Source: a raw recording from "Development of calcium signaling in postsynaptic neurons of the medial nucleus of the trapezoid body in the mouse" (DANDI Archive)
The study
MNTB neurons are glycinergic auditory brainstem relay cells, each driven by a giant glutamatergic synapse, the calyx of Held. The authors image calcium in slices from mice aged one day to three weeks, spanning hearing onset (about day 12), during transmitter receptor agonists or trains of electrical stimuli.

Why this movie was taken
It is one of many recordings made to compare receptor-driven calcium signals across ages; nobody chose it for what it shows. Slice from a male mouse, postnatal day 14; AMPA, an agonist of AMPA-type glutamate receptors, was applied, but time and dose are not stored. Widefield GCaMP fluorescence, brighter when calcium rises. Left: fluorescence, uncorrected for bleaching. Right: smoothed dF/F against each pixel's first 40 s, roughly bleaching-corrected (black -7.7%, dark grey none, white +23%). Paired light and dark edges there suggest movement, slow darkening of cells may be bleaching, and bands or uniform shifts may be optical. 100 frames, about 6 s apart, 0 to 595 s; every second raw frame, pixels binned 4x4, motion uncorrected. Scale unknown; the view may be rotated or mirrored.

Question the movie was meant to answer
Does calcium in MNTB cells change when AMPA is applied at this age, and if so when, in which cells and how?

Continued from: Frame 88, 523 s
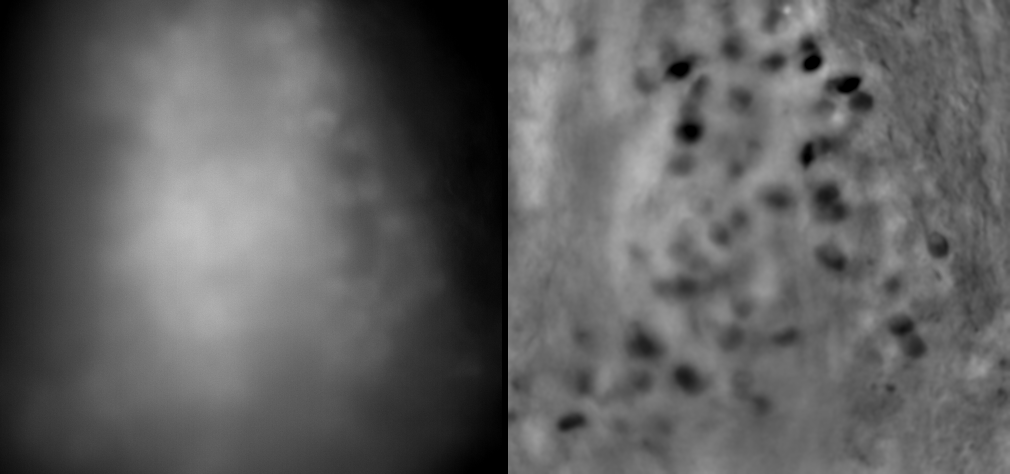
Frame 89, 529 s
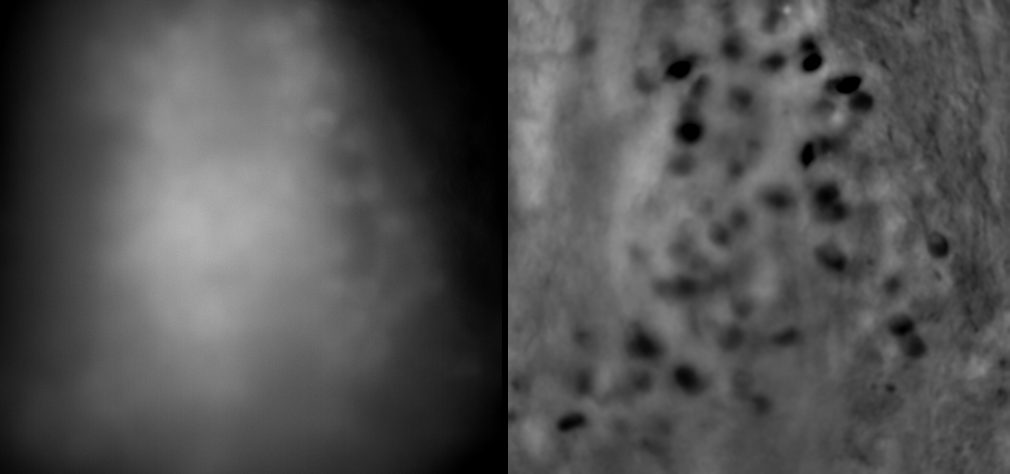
The MNTB neurons do not visibly change their calcium relative to one another over this 6 s step. The whole field darkens abruptly, in raw fluorescence and dF/F alike. However, somata, the hazy tissue between them and the nearly cell-free margin drop together, and the central somata stay about as far above their surroundings as at 523 s. AMPA washout or calcium extrusion should act mainly in responding cells and, judging by the earlier recovery, over tens of seconds, so a dip in illumination or detection is the likelier cause. A small calcium fall shared by all cells could hide within it.

The tissue also slips slightly sideways as it darkens, so a disturbance of the bath or stage may lie behind both. The dark somata look blacker only because the shared drop adds to their existing deficit; their unchanged outlines come from the baseline image and say nothing about swelling or drift. No soma brightens against the drop, so there is still no sign of a second AMPA response.

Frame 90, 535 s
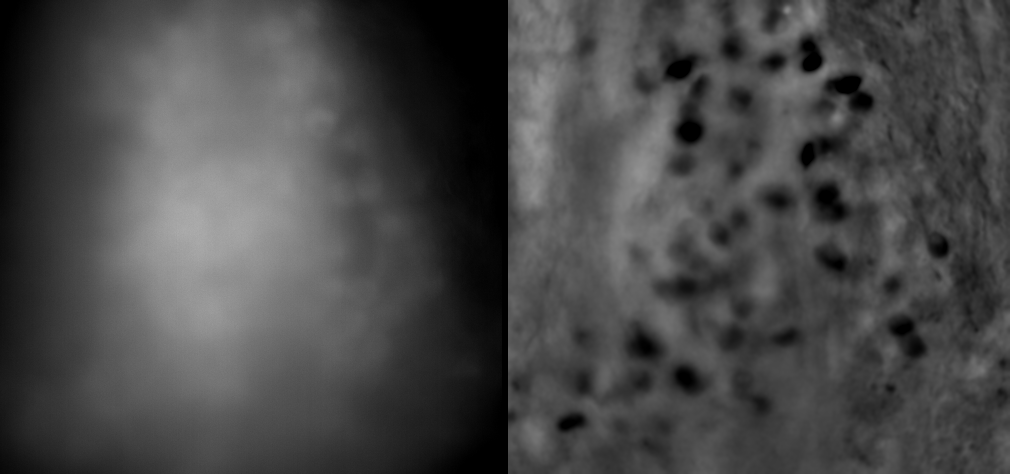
The MNTB neurons again show no separate calcium change. Over this 6 s the whole field dims a little further, so the drop at 529 s was not a one-frame dip, but somata, the haze between them and the nearly cell-free margin still fall together in dF/F. A similar fractional loss in tissue with so few cells fits weaker illumination or detection better than calcium removal, which should be greatest in neurons that responded to AMPA. A small calcium fall common to all of them still cannot be excluded.

The central somata keep their weak, patchy remainder, and a small pale spot between dark cells near the upper sparse margin also persists, so neither shows extra clearance. The slight sideways slip of the tissue continues, while the dark somata keep outlines inherited from the baseline image and so cannot report swelling. No neuron brightens against the dimming, so a second AMPA response remains absent.

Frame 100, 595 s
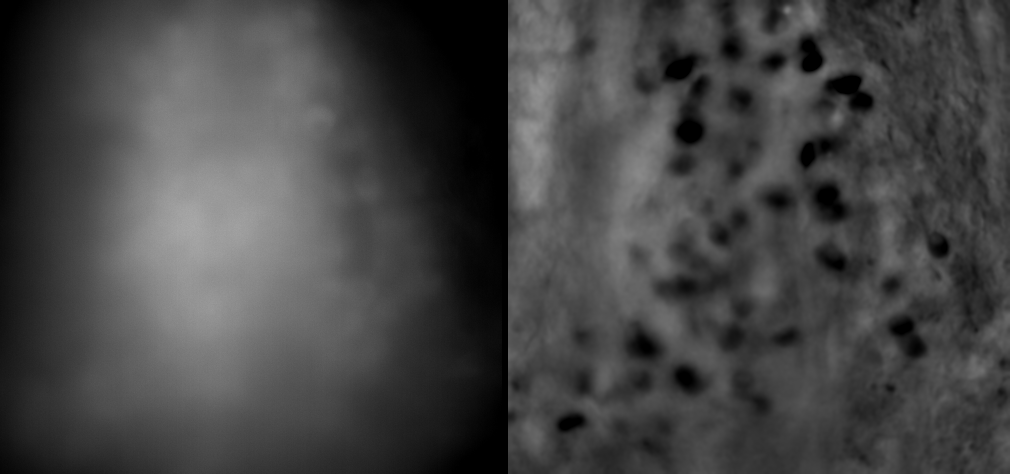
The MNTB neurons end the recording with no second AMPA response and no further recovery that stands out from their surroundings. The whole field darkens slightly by 547 s, lightens again by about 565 s and then changes little. Somata, haze and nearly cell-free margin move together, and this reversal strengthens the case that the earlier dimming was optical rather than calcium extrusion. The central remainder persists in dF/F, but raw fluorescence is now almost pure haze, so single neurons can no longer be judged.

Taken as a whole, the movie supports one AMPA-linked calcium rise beginning near 162 s and crossing the nucleus from the sparse margin over about 10 s. It reversed within two minutes in the clearest margin neuron, but the centre still held roughly two thirds of its gain at 307 s and lost much of the rest in field-wide dimming that is probably optical. Without a recorded application time or a blocker, AMPA remains the probable cause, and the entry route is unresolved. Lasting focus loss or sensor loss also leave it unclear whether every neuron returned fully to resting calcium, or whether the darkest ones responded at all.

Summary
Mature MNTB neurons receive glutamate from the calyx of Held and turn it into precisely timed inhibitory output. Applied AMPA bypasses the calyx; calcium can enter through GluA2-lacking receptors, which other work finds in these neurons [PMC6961283], or through voltage-gated channels, then be buffered and extruded.

The neurons showed no shared calcium rise before 162 s, although the slice was already moving through focus. One bright lower soma lost most of its signal from 72 s while its neighbours held, probably a failing cell. At 162 s somata at the sparse margin, in the upper group and in the centre began to brighten in the same step. Margin cells peaked by about 180 s; the centre and its haze peaked near 192 s and held until about 210 s. The clearest margin neuron recovered fully by about 270 s, but the centre kept roughly two thirds of its gain at 307 s. Later falls came largely as field-wide dimming, at 319-343 and 517-541 s, that is probably optical. No second response appeared.

Dark dF/F patches inherit their outlines from the baseline image, so their steady shapes do not show that cells stayed in place. Raw fluorescence has lost nearly all distinct somata by 499 s.

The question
Yes, with limits. Calcium probably rises in many MNTB neurons at this age, beginning at about 162 s; in the clearest one, fluorescence rises about 60% within one 6 s step without a change in width. Half of the rise is reached at about 161-164 s along the sparse margin, 168 s in the centre and 171 s on the far side. Frames at 156-192 s show the onset, and 198-307 s the recovery.

AMPA is the likely cause. Its application time is unrecorded and no blocker was used, but five other slices given AMPA, aged 8 to 21 days, also begin to brighten at about 156-168 s, as a shared application time would predict. A bath-exchange effect is not excluded, but cannot easily explain the gain of single somata over the haze. Movement in depth prevents a reliable count of responders or proof of full return to rest. Dark somata cannot be called non-responders, because lost focus or sensor could hide their responses. The calcium entry route remains unresolved.

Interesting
1. The response crossed the nucleus from the sparse margin in about 10 s and was lost in the same order: by 234 s the margin kept about 15-30% of its gain, the centre about two thirds. AMPA may reach and leave the margin sooner, or receptors, excitability or calcium removal may differ. The order is clear, its cause uncertain. Uniform glutamate uncaging, or reversing bath flow, would separate delivery from cell properties.

2. One small sparse-side cell seemed to brighten before the rest, but it was narrowing into focus at constant total light. It then responded with the others, did not recover, and grew brighter again until about 288 s, as if calcium were accumulating. Its later fade came with a doubling of its width, so it mostly reports defocus. Confidence in the response is high, in slow accumulation low. A calcium-insensitive marker and depth stacks would test it.

3. Two kinds of signal loss occurred before AMPA acted. Most somata lost definition gradually, simplest as drift, with swelling possible; one lower soma lost its signal within about 25 s and did not visibly respond later, which fits membrane failure and sensor leakage, though a fall from high calcium is possible. A dead-cell dye, a volume marker and depth stacks, comparing vehicle, AMPA and AMPA plus blocker, would distinguish them.

